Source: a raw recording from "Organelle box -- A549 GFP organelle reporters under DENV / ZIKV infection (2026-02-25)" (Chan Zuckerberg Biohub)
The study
Live A549 human lung adenocarcinoma cells, each well carrying one GFP-tagged organelle marker, were imaged in 3D every 6 h on a spinning-disk confocal in two uninfected wells, a Dengue-virus well and a Zika-virus well. With this marker there are 17 uninfected, 9 Dengue and 9 Zika fields.

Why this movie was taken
It is one uninfected control field (well A4), for comparison with infected wells; it was not chosen for any event. Left: GFP-tagged ATP1B3, a plasma membrane marker, as a maximum projection that may not span the whole cell depth, reduced in size and shown at gamma 0.7 with fixed contrast; the brightest parts can saturate. Right: the same field in label-free phase, one plane, reconstructed from brightfield. 0.352 µm per pixel. There are only 4 frames, at 0, 6, 12 and 18 h after the first, so cells can move, divide or detach unseen between them. Bleaching, drift and focus are not corrected. Fields of one well may overlap and are not independent replicates.

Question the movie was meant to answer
Without virus, do the number, shape and arrangement of the cells and the level and distribution of ATP1B3-GFP change over 18 h, and if so how?

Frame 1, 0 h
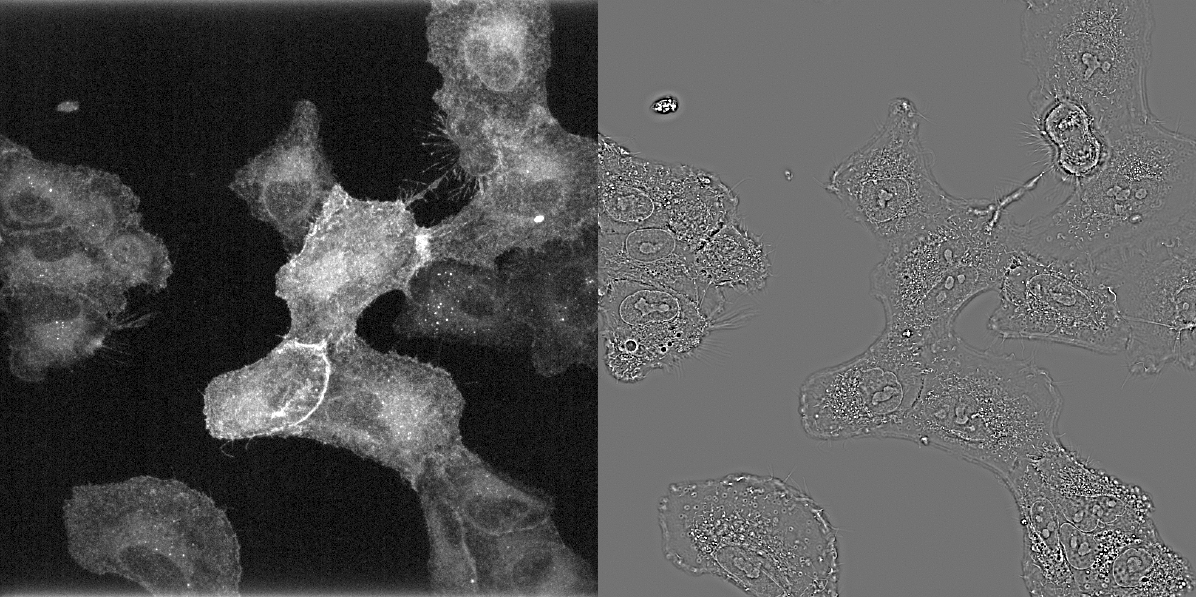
These A549 lung epithelial cells depend on the Na,K-ATPase, which exports three sodium ions and imports two potassium ions per ATP, sustaining ion gradients, membrane potential and cell volume. ATP1B3 is its β3 subunit, a glycoprotein that, as known from other work, helps the catalytic α subunit fold, leave the ER and reach the surface. GFP therefore reports where the subunit is, not how fast the pump works. The 18 h series asks how much uninfected cells rearrange by themselves, the baseline for judging Dengue or Zika effects.

At the start the culture is sparse and healthy-looking: flat, spread cells with clear nuclei and nucleoli form loose islands with ample free space. ATP1B3 covers cell surfaces and fine edge protrusions and is strongest along some contacts, notably the curved border between two central cells, where two membranes seen edge-on, perhaps with local enrichment, add up. Rims around nuclei fit a pool in the ER and nuclear envelope, and scattered puncta are probably endosomes or other transport compartments. Levels differ between cells, the central ones being brightest.

In the upper-right island, a rounded, waisted cell anchored by thin retraction fibres is probably finishing division. It is not bright in ATP1B3, but the projection may miss its upper part.

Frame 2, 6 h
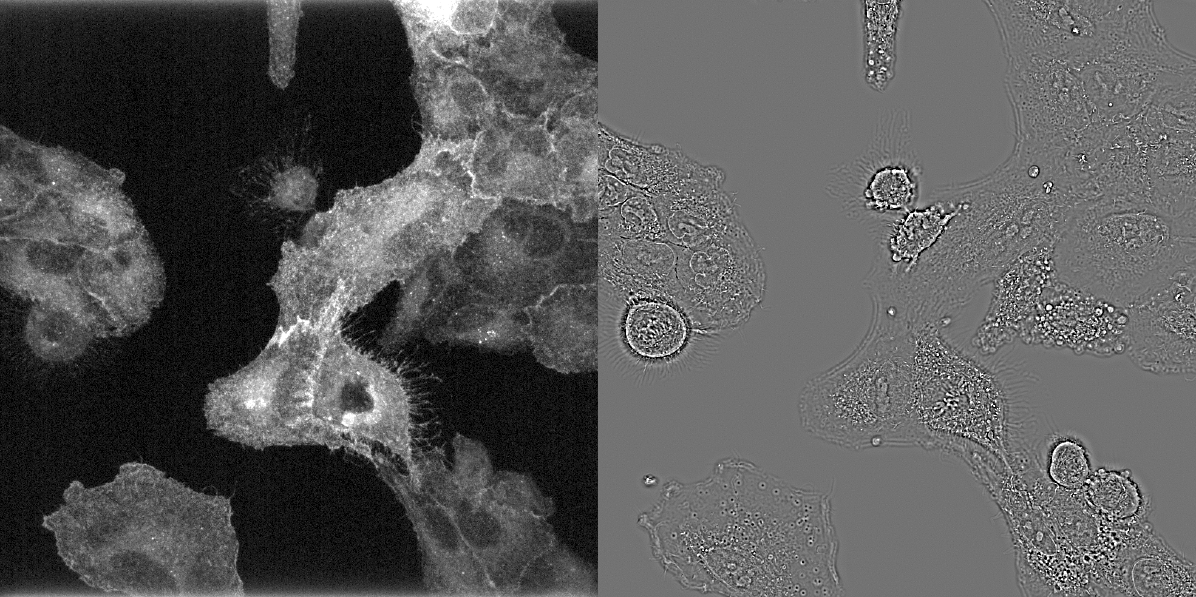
The uninfected cells keep dividing, moving and remaking contacts. The waisted cell is no longer seen, and the upper-right island is more crowded with flat cells, fitting completed division and respreading, though migration may contribute. A newly rounded cell at the left island's edge is probably in mitosis. Three compact touching pairs could be daughters: one at lower right, one above the centre where a spread cell lay, and a granular, beaded pair low in ATP1B3 right of the centre, where one dim flat cell lay. Detachment or stress could also compact cells.

In the central group, the right-hand cell has entered mitosis: phase shows rod-like, apparently condensed chromosomes fanned out as in prometaphase, with no nuclear outline. Its free margin has pulled in, leaving ATP1B3-positive retraction fibres, which in other cells guide daughters back over the mother's footprint (PMC7614879). The chromosome region, about 11 µm across, is low in ATP1B3, as expected if membranes are kept out of it. The bright pool beside it may be endosomes, known elsewhere to cluster at spindle poles (PMC6163544), or Golgi membrane. The smooth curved border has given way to jagged contacts, while ATP1B3-rich borders now stand out in the upper-right island, suggesting membranes pressing together and perhaps β-subunit adhesion, known from other epithelia mainly for β1.

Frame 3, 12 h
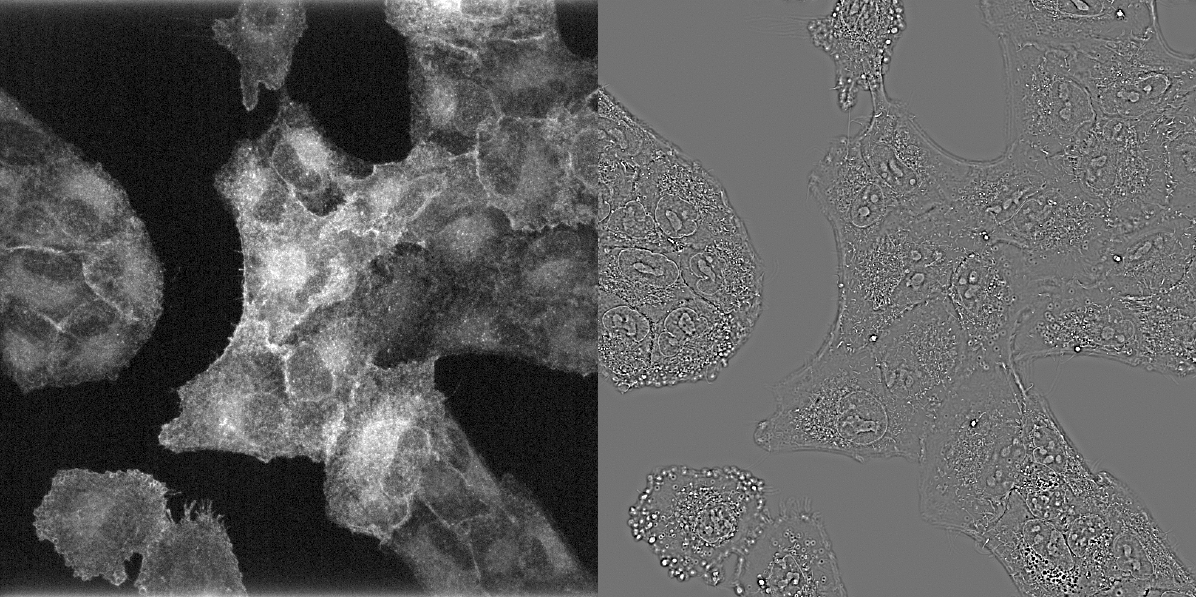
The uninfected cells divide, respread and migrate into free space: cells now cover about 64% of the field, against 52% at 6 h. The central, upper-right and lower-right cells form a broad sheet, while the left island and lower-left cells remain apart. No rounded cells remain: flat cells with clear nuclei lie where the left island's round cell, the lower-right pair and the compact pair above the centre had been, and two flat dim cells where the beaded pair was. This strengthens the mitotic reading and argues against death or lasting detachment, although separation itself fell between frames. At lower left, two cells lie where one large cell was, possibly its daughters; beads around one margin, and along the left island's lower edge where the round cell had been, may be blebs of respreading cells or vesicles.

The central group's mitotic cell has been replaced by two flat cells with nuclei and nucleoli, probably its daughters. Its retraction fibres have gone and the gap beside them is filled, partly by a cell low in ATP1B3, so expression differences persist within the joined sheet. ATP1B3 now outlines more contacts, especially in the left island, whose smooth outer edge suggests cortical tension. The compact ATP1B3 pool is no longer evident, as expected if it belonged to the mitotic arrangement of membranes.

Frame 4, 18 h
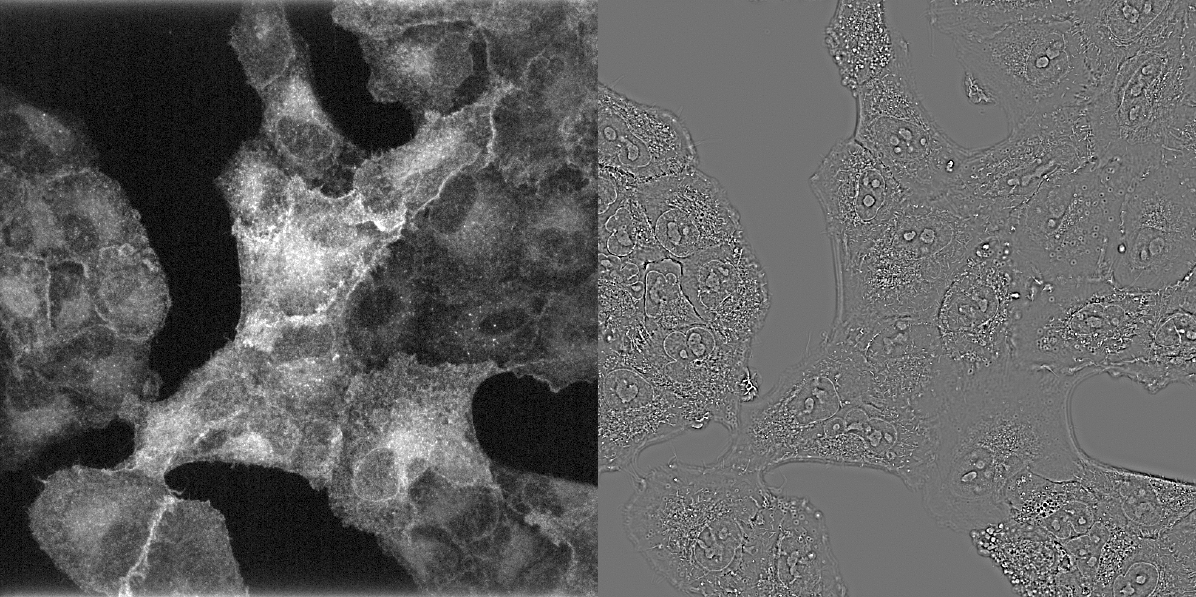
The uninfected islands have knitted together through contact, and cells cover about 73% of the field. The left island has spread downward to meet a protrusion from the central group, which also touches the lower-left pair; the upper cell, tethered only by a thin strand at 12 h, now abuts that group. The lower-left pair has closed its spiky gap into a border about 2.5 times as bright in ATP1B3 as the cell surfaces beside it. Two apposed membranes seen edge-on could give this, perhaps with β3 retained there; the pair's free edges show no such bright rim. Its beaded margin has smoothed, so those beads were reversible; similar beads now edge a lower-right cell. In the central group's lower-left arm, a rounded nucleus lies beside a multilobed one where one was clear, perhaps after an unseen division or a neighbour's migration.

Contacts also turn over: a long border now separates bright central cells from dim right-hand neighbours, while several upper-right outlines have faded. Smooth concave free edges suggest tension between anchored cells. Over 18 h, ATP1B3 stays mainly surface-associated and its average level in cell-covered area varies by only about 6%, so division, contact remodelling, crowding and uneven expression form the baseline for infected wells.

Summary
The Na,K-ATPase keeps these A549 cells' sodium and potassium gradients and volume steady. Its β3 subunit, ATP1B3, is known from other work to help the pump reach the surface, so the GFP reports the subunit's location, not pump activity. At 0 h, flat cells formed loose islands, with ATP1B3 over their surfaces, at some contacts and in puncta; one waisted cell was probably finishing division. By 6 h more cells had rounded or compacted, and a central cell had entered mitosis, with chromosomes apparently condensed, ATP1B3-positive retraction fibres, and a pool of marker beside the chromosomes. By 12 h flat cells occupied these sites, two of them in the mitotic cell's place, supporting unseen divisions. By 18 h the left island and lower-left pair had reached the central group, and that pair shared an ATP1B3-rich border. Probably, division added cells, migration closed gaps, and membranes were repeatedly reassigned between free edges and contacts, while the marker stayed mainly surface-associated.

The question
Partly answered. Cell-covered area rises from about 48% to 52, 64 and 73% of the field, and nuclei counted by eye rise from roughly 18 at 0 h to about 30 at 12 and 18 h, though migration across the field edges contributes an unknown share. Separate islands become one connected sheet with gaps only at 18 h. Cells change from spread to rounded or retracted and back (6 to 12 h), mainly in a pattern fitting division. ATP1B3 shifts locally: the smooth central border at 0 h becomes jagged at 6 h, and new contact lines appear at 12 and 18 h while others fade. Its average level in cell-covered area varies by only about 6%; saturation is slight, but bleaching, focus and limited projection depth still limit measurement of level. Three other uninfected fields fill in similarly, from about half to 68–86% cover, but four frames cannot give division rates.

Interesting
1. ATP1B3-rich borders form where bright cells meet dim neighbours (18 h) and between the lower-left pair, whose border is about 2.5 times as bright as the flanking surfaces, while its free edges show no bright rim. Two membranes seen edge-on could explain this; β3 retention or adhesion is possible. Confidence in the cause is low. Compare a neutral membrane dye with ATP1B3 in 3D, measure recovery after bleaching, and deplete β3.

2. The central cell at 6 h has a chromosome region low in ATP1B3 and a bright pool beside it, not evident at 12 h when two flat cells lie there. This could be endosomes gathered at a spindle pole, Golgi membrane, or thicker cytoplasm. I am fairly confident of the mitotic stage, unsure of the pool's identity. Image every few minutes with DNA, tubulin, Golgi and Rab11 markers.

3. Beads edge compact, probable daughter cells at 6 h, then a lower-left cell and the left island's lower edge at 12 h, where a rounded cell had been. Those beads later smooth, while a lower-right cell is beaded at 18 h. Reversible blebbing during respreading after division would fit, but a flat lower-right cell is already beaded at 0 h, so stress or vesicles remain possible. I am moderately confident of reversibility, less of cause. Fast imaging with actin and DNA markers, plus myosin and caspase inhibitors, could separate these.

